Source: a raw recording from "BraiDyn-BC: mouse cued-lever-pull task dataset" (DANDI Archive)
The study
25 water-restricted, head-fixed mice were imaged over 15 sessions while learning to pull a lever with the right forelimb within 1 s of a tone and hold it for a water drop. The collection was made to relate cortex-wide activity to movement and to behavioural change during learning.

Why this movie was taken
It is one excerpt of many, not chosen for its content. Awake female VG1-GC#73 (VGluT1-Cre::Ai162, 117 days old), training day 3. GCaMP6s in excitatory neurons reports population calcium, imaged through intact skull. Olfactory bulbs at top, visual cortex at bottom, left hemisphere on the left. Left panel: blue-excited fluorescence, fixed contrast. Right panel: blue minus violet dF/F against each pixel's 25th percentile in this clip, -6.6% (black) to +24.4% (white); brighter is more active, some blood-flow signal remains on vessels. Each of 199 frames averages 9 raw frames, about 0.3 s apart, 0 to 59.4 s, so faster events blur. Scale not recorded. Tones followed by successful pulls: 3.9, 27.1, 51.2 s; water: 4.0, 27.3, 51.3 s. Many other pulls occur between tones (e.g. 8.8-11.1, 22.6-23.6, 32.9-34.0 s); lick-sensor contacts cover much of the clip. Body movement is highest at 28-30 s and 52-54 s.

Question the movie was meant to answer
Does activity across dorsal cortex change around tones, pulls, licking, water and body movement, and if so where and when?

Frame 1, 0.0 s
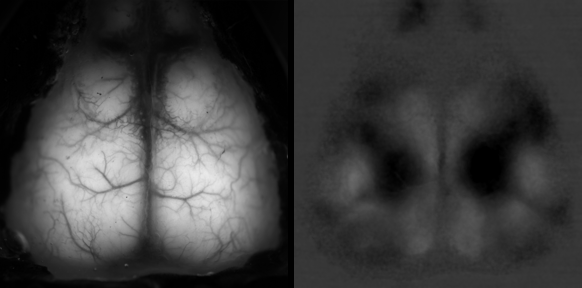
This is the dorsal cortex of an awake mouse, with motor areas toward the front, somatosensory areas in the middle and flanks, and retrosplenial and visual cortex behind. Excitatory neurons carry GCaMP6s; when they spike, calcium enters and the indicator brightens, so each pixel sums thousands of cells and their processes, mostly in upper layers. Callosal and long-range connections usually make the two hemispheres co-vary. A right-forelimb pull should engage left motor and forelimb sensory cortex through crossed pathways, while licking, posture and arousal tend to recruit both sides. The recording asks where and when these signals appear as the mouse learns the tone-pull-water sequence.

Now, almost 4 s before the first tone, the cortex is not uniformly at rest. Both central sensorimotor regions, probably the limb and trunk representations, sit below their own 25th-percentile baseline, more deeply and broadly on the right. Lateral patches, probably whisker cortex, and bands beside the midline are modestly raised. This near-mirror pattern suggests a shared brain state with low limb-area activity rather than one-sided pull drive. It could be a trough after an earlier movement, but one frame cannot show that, and incompletely corrected blood volume could deepen the dark areas.

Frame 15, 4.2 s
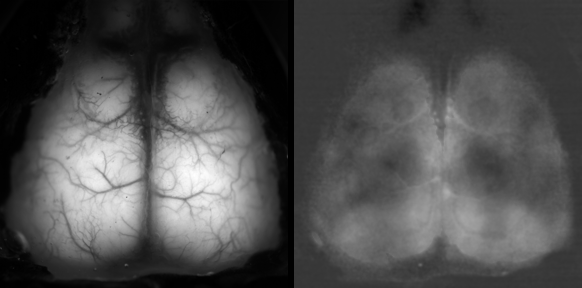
The cortex has swung from a low sensorimotor state into a broad, two-sided activation around the tone, pull and water. An earlier burst at 0.6 s, strongest in right frontal and lateral cortex, accompanies a listed untoned pull (0.2-0.6 s), so such surges need no tone but are not movement-free; its right lead is not what crossed right-forelimb drive alone predicts. As it faded, left visual cortex stayed raised until about 1.2 s and a right lateral patch, probably whisker cortex, until 1.5 s, perhaps from left-whisker movement or touch. Limb and trunk areas then fell below baseline again, so the opening trough is a recurring state.

From about 3.0 s, before the tone, retrosplenial and other midline cortex rose to about 10-13% while the limb areas stayed low. That rise cannot be a response to the tone. Body movement averages only 0.2 of the session mean here, which fits quiet waiting, although lick contacts are still listed. By 4.2 s motor, midline and visual regions are raised together, and the hindlimb-trunk areas have only just returned to baseline. Left forelimb cortex does not stand out, so probably arousal, licking and posture dominate over crossed pull drive. With tone, pull and water within about 0.1 s, their contributions cannot be separated; bright vessel edges are probably residual blood-flow or motion signal.

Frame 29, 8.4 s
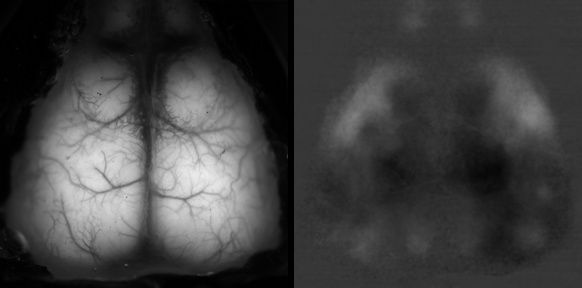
After the reward, activity narrows from a cortex-wide surge to the body and limb maps, then shifts to lateral frontal cortex, while the lever is held pulled until 7.6 s. By 4.8 s motor, lateral somatosensory and limb cortex are raised together. Paired central patches, probably hindlimb and trunk cortex with adjoining forelimb cortex, peak near 5.4 s at almost 20% on both sides, more than a second after water. This suggests feedback from holding, drinking and posture, with slow GCaMP6s decay prolonging it. The left trunk patch outlasts the right, as crossed right-limb input might produce, but right forelimb cortex briefly re-strengthens at 7.5 s above the left, so the response is clearly bilateral.

Visual cortex drops below baseline by about 6.3-6.9 s, still during the hold, so regions disengage at different times. Limb cortex follows once the lever is released, returning by 8.4 s to the familiar trough, deeper on the right; delayed blood-volume change may exaggerate it. Meanwhile, both anterolateral bands strengthen, probably orofacial sensorimotor cortex engaged by licking. They precede the pull beginning at 8.8 s, so preparation is possible but unproven. The olfactory bulbs also rise from about 5.4 s, perhaps with sniffing, though blood flow could contribute.

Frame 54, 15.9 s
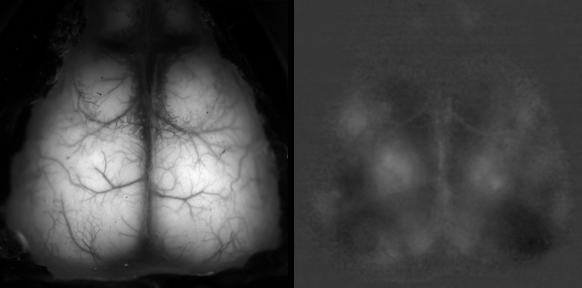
Left forelimb cortex now shows the one-sided activation expected from a right-limb pull. At 9.6 s, during the untoned pull listed at 8.8-11.1 s, left central-lateral cortex, probably forelimb sensorimotor, clearly exceeds its right counterpart (about 16% against 6%), on top of a broad two-sided rise. Crossed motor drive and touch or proprioceptive feedback could both contribute; the bright midline sinus is probably blood-flow or motion signal. This focus has mostly faded by 10.8 s, although the pulling runs on, so activity may follow particular movements rather than lever engagement throughout.

By 12.0 s limb and lateral cortex fall into a deep trough on both sides, perhaps exaggerated by delayed blood-volume change. They recover by 12.6 s with the next listed pull (12.2-13.2 s), this time with right forelimb cortex slightly ahead, so a left lead does not come with every pull. At 14.4-14.7 s, just after another short pull ends at 14.0 s, paired hindlimb-trunk patches and anterolateral cortex are strongly raised without tone or water. The near-symmetry favours posture or whole-body movement. Paired medial frontal patches stay comparatively low, so the surge is selective. As it subsides, right lateral, probably whisker, cortex and right medial frontal cortex rise together briefly at 15.6 s; by 15.9 s weaker central patches remain, larger on the left.

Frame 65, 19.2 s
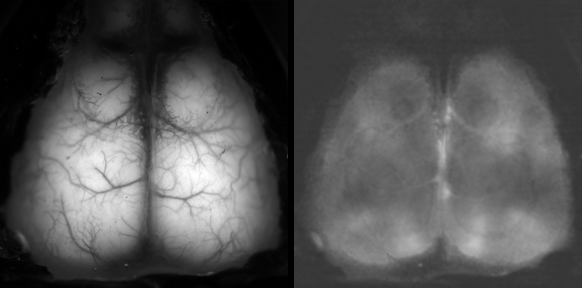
The cortex repeats the sequence seen before the first tone, this time with no tone or water but again into a pull: limb and face areas go quiet, the midline rises, then nearly everything activates. A brief two-sided sensorimotor surge follows the short pull listed at 15.9-16.1 s and collapses between 16.5 and 17.1 s. By 18.0 s medial frontal and retrosplenial cortex are clearly raised while paired limb and anterolateral areas are far below baseline. The medial frontal patches stayed low during the 14.7 s surge, so these networks can trade places. This resembles the opposition between default-mode-like midline and lateral sensorimotor networks reported in other mice. The olfactory bulbs also dip, perhaps with a pause in sniffing, though the lick sensor lists no break and delayed blood-volume change may deepen all these troughs.

The medial frontal rise fades by 18.6 s, while retrosplenial and medial visual cortex remain active. By 19.2 s, during a listed untoned pull (18.9-19.4 s), motor and lateral areas have rebounded and visual cortex is strong. A focus in right frontal-lateral sensorimotor cortex exceeds its left counterpart although the right forelimb is pulling, so crossed drive does not dominate and licking, posture or the other limb probably contributes. The midline rise began before this pull, so it cannot be feedback from it. The bright sinus is probably blood-flow or motion signal.

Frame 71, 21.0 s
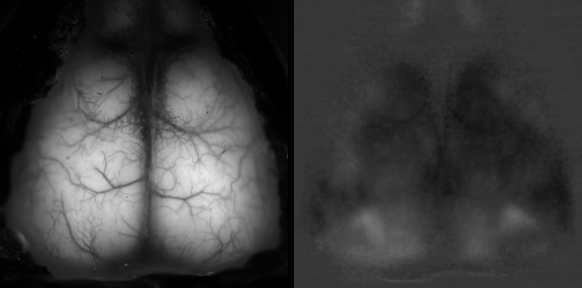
The cortex completes the surge that began with the 18.9-19.4 s pull, with no tone or water, and activity again passes from face and frontal maps to the body map, as it did after the reward. The right frontal-lateral focus peaks at 19.5 s and spreads laterally, with a weaker left counterpart. By 20.1-20.4 s paired central patches, probably hindlimb-trunk cortex, lead the anterior cortex after the pull has ended. Body movement averages only 0.3 of the session mean over 20-22 s and lick contacts stop at 19.5 s, so a large postural movement is unlikely; small limb movements, feedback from releasing the lever or slow GCaMP6s decay could remain. The medial frontal patches stay comparatively low, and the olfactory bulbs rise from 19.5 s before fading, perhaps with sniffing.

Left visual cortex flares from 19.8 s to about 20% at 20.1 s, twice the right and the strongest signal in the cortex at that moment. Right-eye input or an eye movement could explain this, but neither is listed here. After the reward visual cortex disengaged before limb cortex; here it outlasts it, so that order is not fixed. By 21.0 s frontal and limb cortex are below baseline, perhaps deepened by blood volume, while paired foci at the anterolateral visual border, possibly higher visual or parietal areas, newly stand out.

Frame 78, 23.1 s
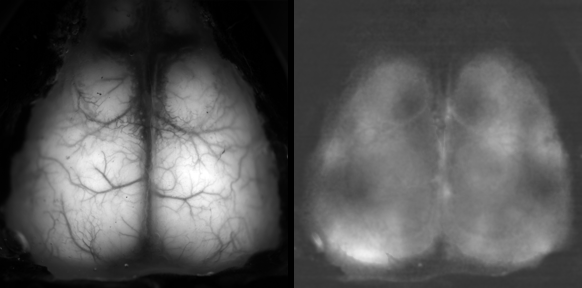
The cortex runs its quiet-midline-global sequence a third time, again into a pull without a tone, as at 18.9 s. By 21.6 s limb, frontal and lateral cortex sink into a deep two-sided trough, about 1.5 s after the body-map surge, a delay at which increased blood volume could exaggerate it; body movement is also low, so a genuinely quiet state is plausible. The paired foci at the visual border persist through it. By 22.2 s medial frontal, retrosplenial and visual cortex are raised around still-silent limb areas, along with a right lateral patch, probably whisker cortex. This comes before the pull listed at 22.6 s, so it cannot be feedback from that pull; the further visual and retrosplenial rise to about 10% at 22.5 s is too close to it for that argument. The repetition suggests a shift from quiet to movement readiness, though anticipation remains a guess.

By 22.8 s nearly all cortex is active, and by 23.1 s the medial frontal patches are again relatively low. During the pull a right sensorimotor focus slightly exceeds its left counterpart, unlike at 9.6 s, so licking, posture or the other limb probably contributes. Left posterolateral visual cortex flares again, to about 16% against 9% on the right, perhaps with vision or eye movement; the field does not shift, so motion is an unlikely cause.

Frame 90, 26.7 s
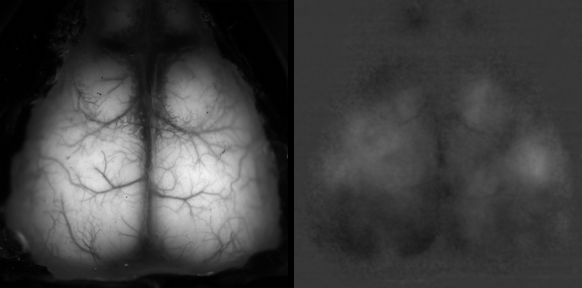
Limb and trunk cortex takes over as the listed pull ends, then whisker-related networks replace it just before the next tone. By 23.4-23.7 s both limb maps surge, most intensely in right forelimb-hindlimb cortex (forelimb about 24% against 16% on the left). That side argues against crossed right-forelimb drive alone; left-limb movement or a postural shift is likely. Paired hindlimb-trunk patches then stay active through 26.1 s, re-strengthening to about 20% at 24.9 s. No pull and no lick contact is listed in this stretch, so neither is needed for body-map activity; repeated input, perhaps continuing postural adjustment, sustains it rather than slow indicator decay alone. Left forelimb cortex exceeds the right by 26.1 s, still without a pull. Meanwhile medial frontal and lateral, probably whisker, cortex are low together.

From 26.4 s the limb patches collapse and those two silenced regions rise, more strongly on the right by 26.7 s. Their joint fall and rise fits the known reciprocal wiring between whisker sensory and frontal motor cortex, perhaps as whisking resumes. Left visual and retrosplenial cortex and the olfactory bulbs dip slightly below baseline. The tone is still 0.4 s away, so it cannot be the cause, and this pre-tone state lacks the midline rise seen at 3.6 s.

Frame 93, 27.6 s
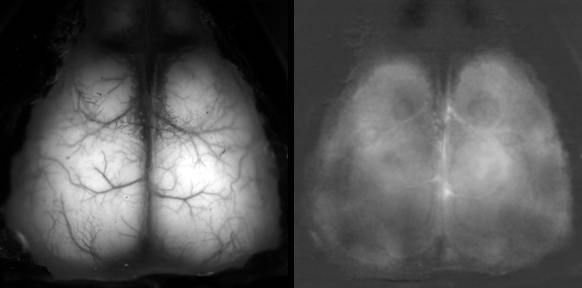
The second tone-pull-water sequence again ends in a cortex-wide activation, but it starts from a different state and spreads in a different order. The whisker-frontal activity fades by 27.0 s, leaving nearly all cortex low around tone onset; a right lateral remnant persists. By 27.3 s frontal and central cortex begin to rise, while visual cortex stays well below baseline on both sides. Motor and somatosensory cortex then surge together by 27.6 s, with visual cortex recovering only partly. Vision is therefore unlikely to drive this onset, and the posterior rise seen before the first tone is not required.

Medial frontal patches become relatively low islands, as in earlier surges. Right hindlimb-trunk cortex exceeds the left, whose core lags, so crossed right-forelimb drive is not dominant; a postural shift beginning the strong body movement listed from 28 s is plausible. Tone, pull and water remain inseparable at this frame averaging. The olfactory bulbs stay low, and the bright sinus probably reflects blood flow or motion.

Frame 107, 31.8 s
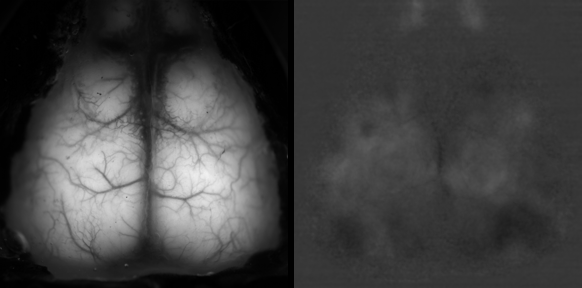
The limb and trunk map now carries the strongest and longest activation so far. It spans the pull held until 30.1 s and the listed peak in body movement at 28-30 s. Right forelimb-hindlimb cortex leads at 28.2 s. Paired hindlimb-trunk patches dominate by 29.1-29.7 s, and left cortex broadens toward the forelimb area by 30.3 s. The maps then reach their maximum, about 24% on both sides, at 30.6 s, after the lever is released and after the movement average has fallen. Activity therefore does not simply scale with body movement: release, continued drinking and slow GCaMP6s decay probably add to feedback from different limbs. Paired far-lateral foci accompany it, possibly secondary somatosensory or face cortex. Medial frontal patches stay comparatively low, although they too brighten to 7-8% in this late phase.

Right and medial visual cortex fall below baseline by 31.2-31.5 s while limb cortex is still raised, repeating the order after the first reward, but a left visual patch stays active through 31.2 s. Limb cortex then collapses to near baseline by 31.8 s; such a fast fall may combine reduced spiking with rising blood volume. The olfactory bulbs, up by 29.1 s, outlast the cortical surge, perhaps reflecting continued sniffing, though blood flow could contribute.

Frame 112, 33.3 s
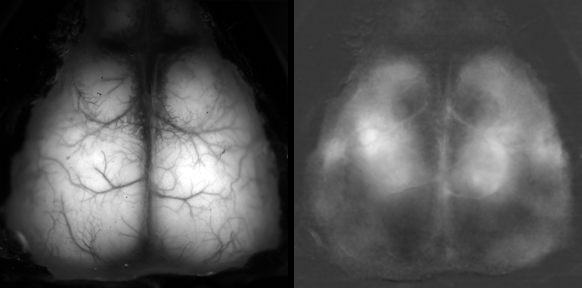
Left forelimb cortex now shows the one-sided activation expected from a right-forelimb pull, for the second time after 9.6 s. As the listed pull starts at 32.9 s, the left lead is immediate: at 33.0 s left central-lateral cortex, probably forelimb sensorimotor, reaches about 16% against 7% on the right. By 33.3 s it is a compact focus near 20%, and the right has already climbed to about 15%. The same spot was among the lowest at 32.4 s, so it switched from quiet to peak within a second. Crossed motor drive and limb feedback probably both contribute. Paired hindlimb-trunk patches and far-lateral foci, possibly secondary somatosensory or face cortex, suggest bracing or licking accompanies the pull, while medial frontal patches again stay low.

The lead-in varies the earlier sequence: retrosplenial cortex rises only weakly, to about 3% at 32.1 s, as frontal and lateral cortex fall, and it fades into a two-sided trough, deepest frontally and laterally, before the surge. A strong, lingering midline rise is therefore not required. Central hindlimb-trunk cortex begins recovering at 32.7 s, before forelimb cortex and around or just before the pull, so postural preparation is possible. The olfactory bulb signal fades by 32.1 s.

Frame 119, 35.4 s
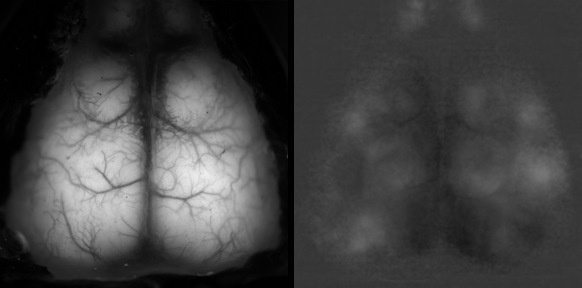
Limb cortex passes from a left-led forelimb response to a symmetrical body-map state, then disengages after the pull. The left forelimb lead is brief: by 33.6 s the matching right region is almost as active, so callosal coupling, bracing or left-limb movement probably joins the crossed right-limb drive. The left focus stands out again at 34.2 s, just after the listed pull ends, perhaps from releasing or repositioning the limb.

By 34.8 s the forelimb and far-lateral foci have faded, leaving paired hindlimb-trunk patches and anterolateral bands. This repeats the earlier shift toward the body map and suggests postural feedback. Lateral, probably whisker, cortex and medial frontal cortex are low together. The limb patches then collapse within about 0.6 s, and by 35.4 s right whisker cortex rises with a weaker right medial frontal patch, echoing their pairing at 26.7 s. Retrosplenial cortex is below baseline, perhaps deepened by blood volume. The olfactory bulbs rise from 33.9 s and outlast the surge, as after 29.1 s, possibly with sniffing.

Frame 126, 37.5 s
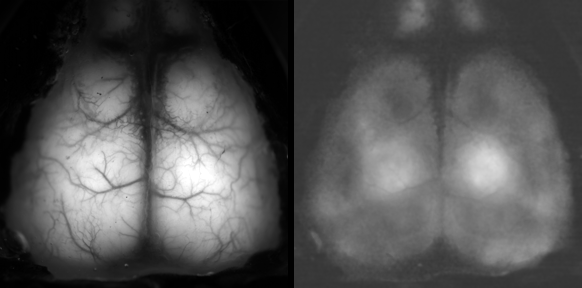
The cortex runs its quiet-posterior-global sequence again, with no tone or water but once more into a listed pull (36.3-36.9 s), and ends in the hindlimb-trunk map. As right whisker activity fades at 35.7 s, paired posterolateral foci, probably visual or higher visual areas, stand out. By 36.0 s both limb regions are in a trough while retrosplenial and visual cortex are raised, so posterior cortex again leads, before the pull starts and therefore not as feedback from it. Nearly all cortex has recovered by 36.6 s, and retrosplenial activity persists into the rise, unlike at 32.1 s.

During the pull left forelimb cortex is clearly ahead, about 7% against 2% at 36.6 s and 10% against 4% at 36.9 s. This is a third left lead, weaker than at 9.6 and 33.0 s, and it fits crossed motor drive and limb feedback. Once the lever is released, the right hindlimb-trunk patch overtakes it and is strongest by 37.5 s, which favours postural or left-limb movement with sensory feedback. Medial frontal patches stay relatively low. The olfactory bulbs fade by 36.6 s and brighten with the limb map, perhaps as sniffing resumes, though blood flow could contribute.

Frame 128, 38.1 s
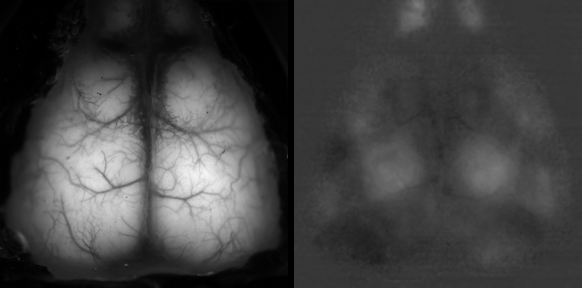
The surge drains away within about 0.6 s, and the hindlimb-trunk maps are the last cortical areas to disengage. Left visual cortex weakens first, by 37.8 s, and is below baseline by 38.1 s, while both limb patches remain raised. This repeats the visual-before-limb order seen after the first reward and at 31.2 s. A small right posterior visual patch persists, so the two visual cortices decouple; an eye movement or left-eye input is possible.

The right hindlimb-trunk patch loses most of its lead, leaving a nearly symmetrical pair. The left-limb or postural component has probably ended, with shared body feedback and slow GCaMP6s decay remaining. The steep fall suggests that rising blood volume adds to reduced spiking. Anterolateral bands, probably orofacial cortex, linger faintly, while left lateral, probably whisker, cortex and the medial frontal patches are low. The olfactory bulbs again outlast the surge, possibly with continued sniffing.

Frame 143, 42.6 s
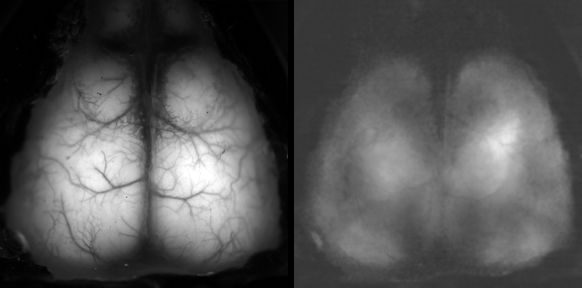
The cortex restarts with the next pulls: the hindlimb-trunk maps dip almost to baseline at 38.4 s, then two surges follow without tone or water. During the listed pull at 38.5-39.6 s, paired far-lateral foci, possibly secondary somatosensory or face cortex, appear by 38.7-39.0 s and peak near 39.6 s, with right forelimb cortex ahead of the left. By 40.2 s, after release, activity has moved into the hindlimb-trunk maps and right forelimb cortex, while lateral, probably whisker, cortex falls behind, so the face-to-body order recurs.

By 41.1 s visual cortex is below baseline on both sides while limb cortex is still slightly raised, again disengaging first. By 41.7 s nearly all cortex is in a shallower, cortex-wide trough, perhaps exaggerated by blood volume, and at 42.0 s posterolateral visual foci have recovered first, without a retrosplenial lead. A very short pull at 42.0-42.2 s follows, and by 42.6 s nearly all cortex is active, led by right forelimb sensorimotor cortex at about twice the left. A right lead so soon after a right-limb pull shows that crossed drive does not dominate; left-forelimb bracing or postural movement is likelier. The olfactory bulbs rose with the 40.2 s activity but are back near baseline at 42.6 s, so they need not join each surge.

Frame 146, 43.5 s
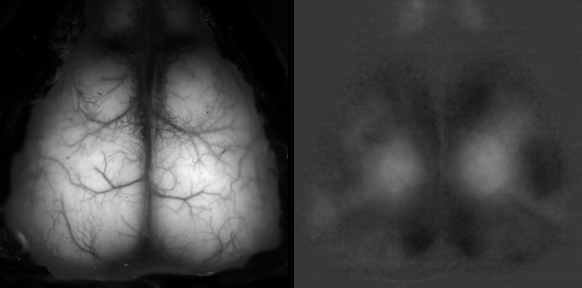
Right forelimb cortex hands over to the paired hindlimb-trunk maps within about 0.3 s, repeating the limb-to-body-map progression, again without tone or water. By 42.9 s the right-sided peak has moved backward and toward the midline, while its left counterpart strengthens. This suggests that a left-forelimb-biased movement is joined by postural adjustment and bilateral body feedback, although spread through local sensorimotor connections could also contribute.

By 43.5 s the body maps are a nearly symmetrical, fading pair, and only a weak forelimb tail remains on the right. Whisker cortex has fallen below baseline, most deeply on the right, together with medial frontal cortex, extending their joint silence during body-map activity. Medial visual and retrosplenial cortex also sink while the body maps persist, so posterior cortex again disengages first; rising blood volume may deepen these dips. The olfactory bulbs begin rising at 42.9 s and stay raised as cortex declines, so they join this surge late, possibly with sniffing.

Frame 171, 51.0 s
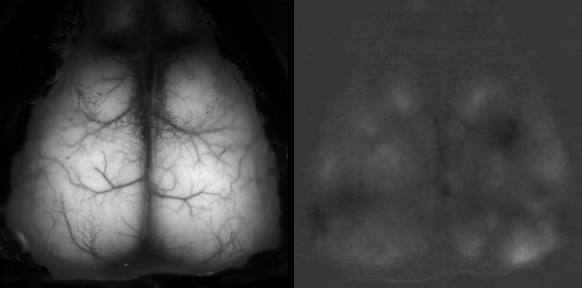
Strong hindlimb-trunk drive ends, and the cortex passes through weaker, more varied surges before the third tone. A widespread rise follows the listed pull at 44.5-44.9 s, strongest in far-lateral cortex; left forelimb cortex exceeds the right, as crossed pull drive would predict. Right whisker and medial frontal cortex, silent at 43.5 s, take part, which fits their reciprocal wiring and possible renewed whisking. At 47.1 s, with the pull at 47.0-47.2 s, retrosplenial cortex leads at about 12% with medial frontal cortex at 7-9%, and by 47.4 s left forelimb cortex again exceeds the right. Medial frontal cortex can therefore join a surge; its silence returns at 48.0-48.6 s as body maps reappear, larger on the right, together with low whisker cortex.

Right posterolateral visual cortex stands out at 45.9 s and repeatedly afterward while its left counterpart stays weaker; left-eye input or an eye movement is possible. By 49.2 s limb and lateral cortex are in a deep trough, mostly on the left, with small medial frontal patches already raised. The body maps then return at 50.1-50.7 s, to about 10%, with no pull or lick contact listed, so neither is required. By 51.0 s paired medial frontal patches rise while right forelimb-lateral cortex is low. Readiness is possible, but averaging places this frame too close to the tone to establish anticipation.

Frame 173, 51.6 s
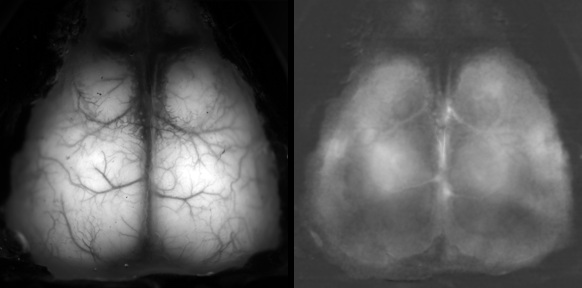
The third tone-pull-water sequence recruits medial frontal and lateral cortex first, then hands over to a cortex-wide surge that is strongest in left limb-trunk cortex. At 51.3 s the paired medial frontal patches, already rising at 51.0 s, reach 8-10% with far-lateral, probably whisker or face, cortex, both more on the right, while right forelimb-lateral cortex is still low. Medial frontal cortex was also slightly ahead at 27.3 s, in the second sequence. By 51.6 s the gap has filled. The medial frontal patches are not silenced: they hold at about 8-11% while surrounding motor and limb cortex climbs past them, so they become relatively low islands because the rest of the cortex joins.

Left central cortex, probably hindlimb-trunk with adjoining forelimb, leads most clearly at 51.3 s (7-8% against 1-4% on the right) and still exceeds the right at 51.6 s. This is the first rewarded pull with a left lead, as crossed right-limb drive and feedback would predict, although posture may contribute. Visual cortex rises only modestly, again arguing against visual drive. Tone, pull and water remain inseparable; the bright sinus and veins are probably blood-flow or motion signal.

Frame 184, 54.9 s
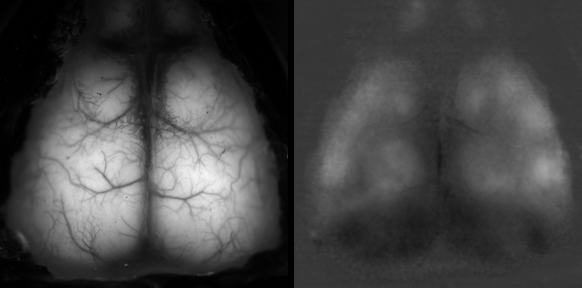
The hindlimb-trunk maps dominate for about 2 s after the reward, while the lever is held until 53.6 s and body movement reaches its second listed peak (52-54 s), as happened at 28-30 s. The left lead seen at the pull fades by 52.2 s as the right map catches up, then partly returns at 53.4-53.7 s around the release. Holding, posture, drinking and limb feedback overlap here, so a persisting share of pull drive cannot be excluded. Far-lateral foci, possibly secondary somatosensory or face cortex, peak early, and the olfactory bulbs rise from 52.5 s, perhaps with sniffing.

By 54.3 s, after release, the body maps are falling but still exceed whisker and medial frontal cortex, which are low together, near baseline on the left. Within 0.6 s this reverses: the body maps fade while whisker cortex, strongest on the right, and both medial frontal patches rise. This is the clearest case of their shared rebound, favouring reciprocally coupled networks and perhaps resumed whisking. Visual and retrosplenial cortex again disengage before the body maps and are below baseline by 54.9 s, possibly deepened by delayed blood volume.

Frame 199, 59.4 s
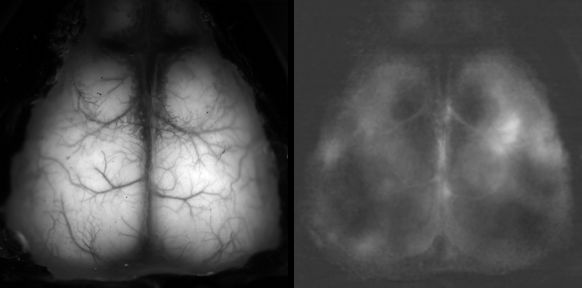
The cortex builds one more body-map surge with no tone or water, during listed pulls at 55.6-56.8 and 57.1-57.3 s, then ends the clip entering another. By 55.5-55.8 s visual cortex has recovered, and whisker and medial frontal cortex have gone quiet again as the hindlimb-trunk maps return. These maps become nearly symmetrical and strongest at 57.0-57.3 s, favouring posture and bilateral body feedback over one-sided pull drive, with the right outlasting the left at 57.9 s, when left whisker cortex is low. By 58.2 s, as the body maps fade, whisker and medial frontal cortex rise together on both sides, to about 4-6%. This repeats the shared rebound of 54.9 s, more weakly and briefly: both are low again by 58.8 s.

At 58.5 s retrosplenial and medial visual cortex rise while left limb cortex is low, as before earlier surges, with right forelimb cortex already active as a thin arc. A pull is listed from 58.8 s, so this midline rise again precedes one. By 59.4 s, with the right forelimb still pulling, a strong right forelimb-lateral focus leads a broad rise, about 17% against 7% on the left. Crossed pull drive alone would favour the left, so bracing, left-limb or postural movement probably contributes. Across the clip, cortex-wide surges recur with and without reward, most accompany pulls, and pulls only sometimes add a left lead.

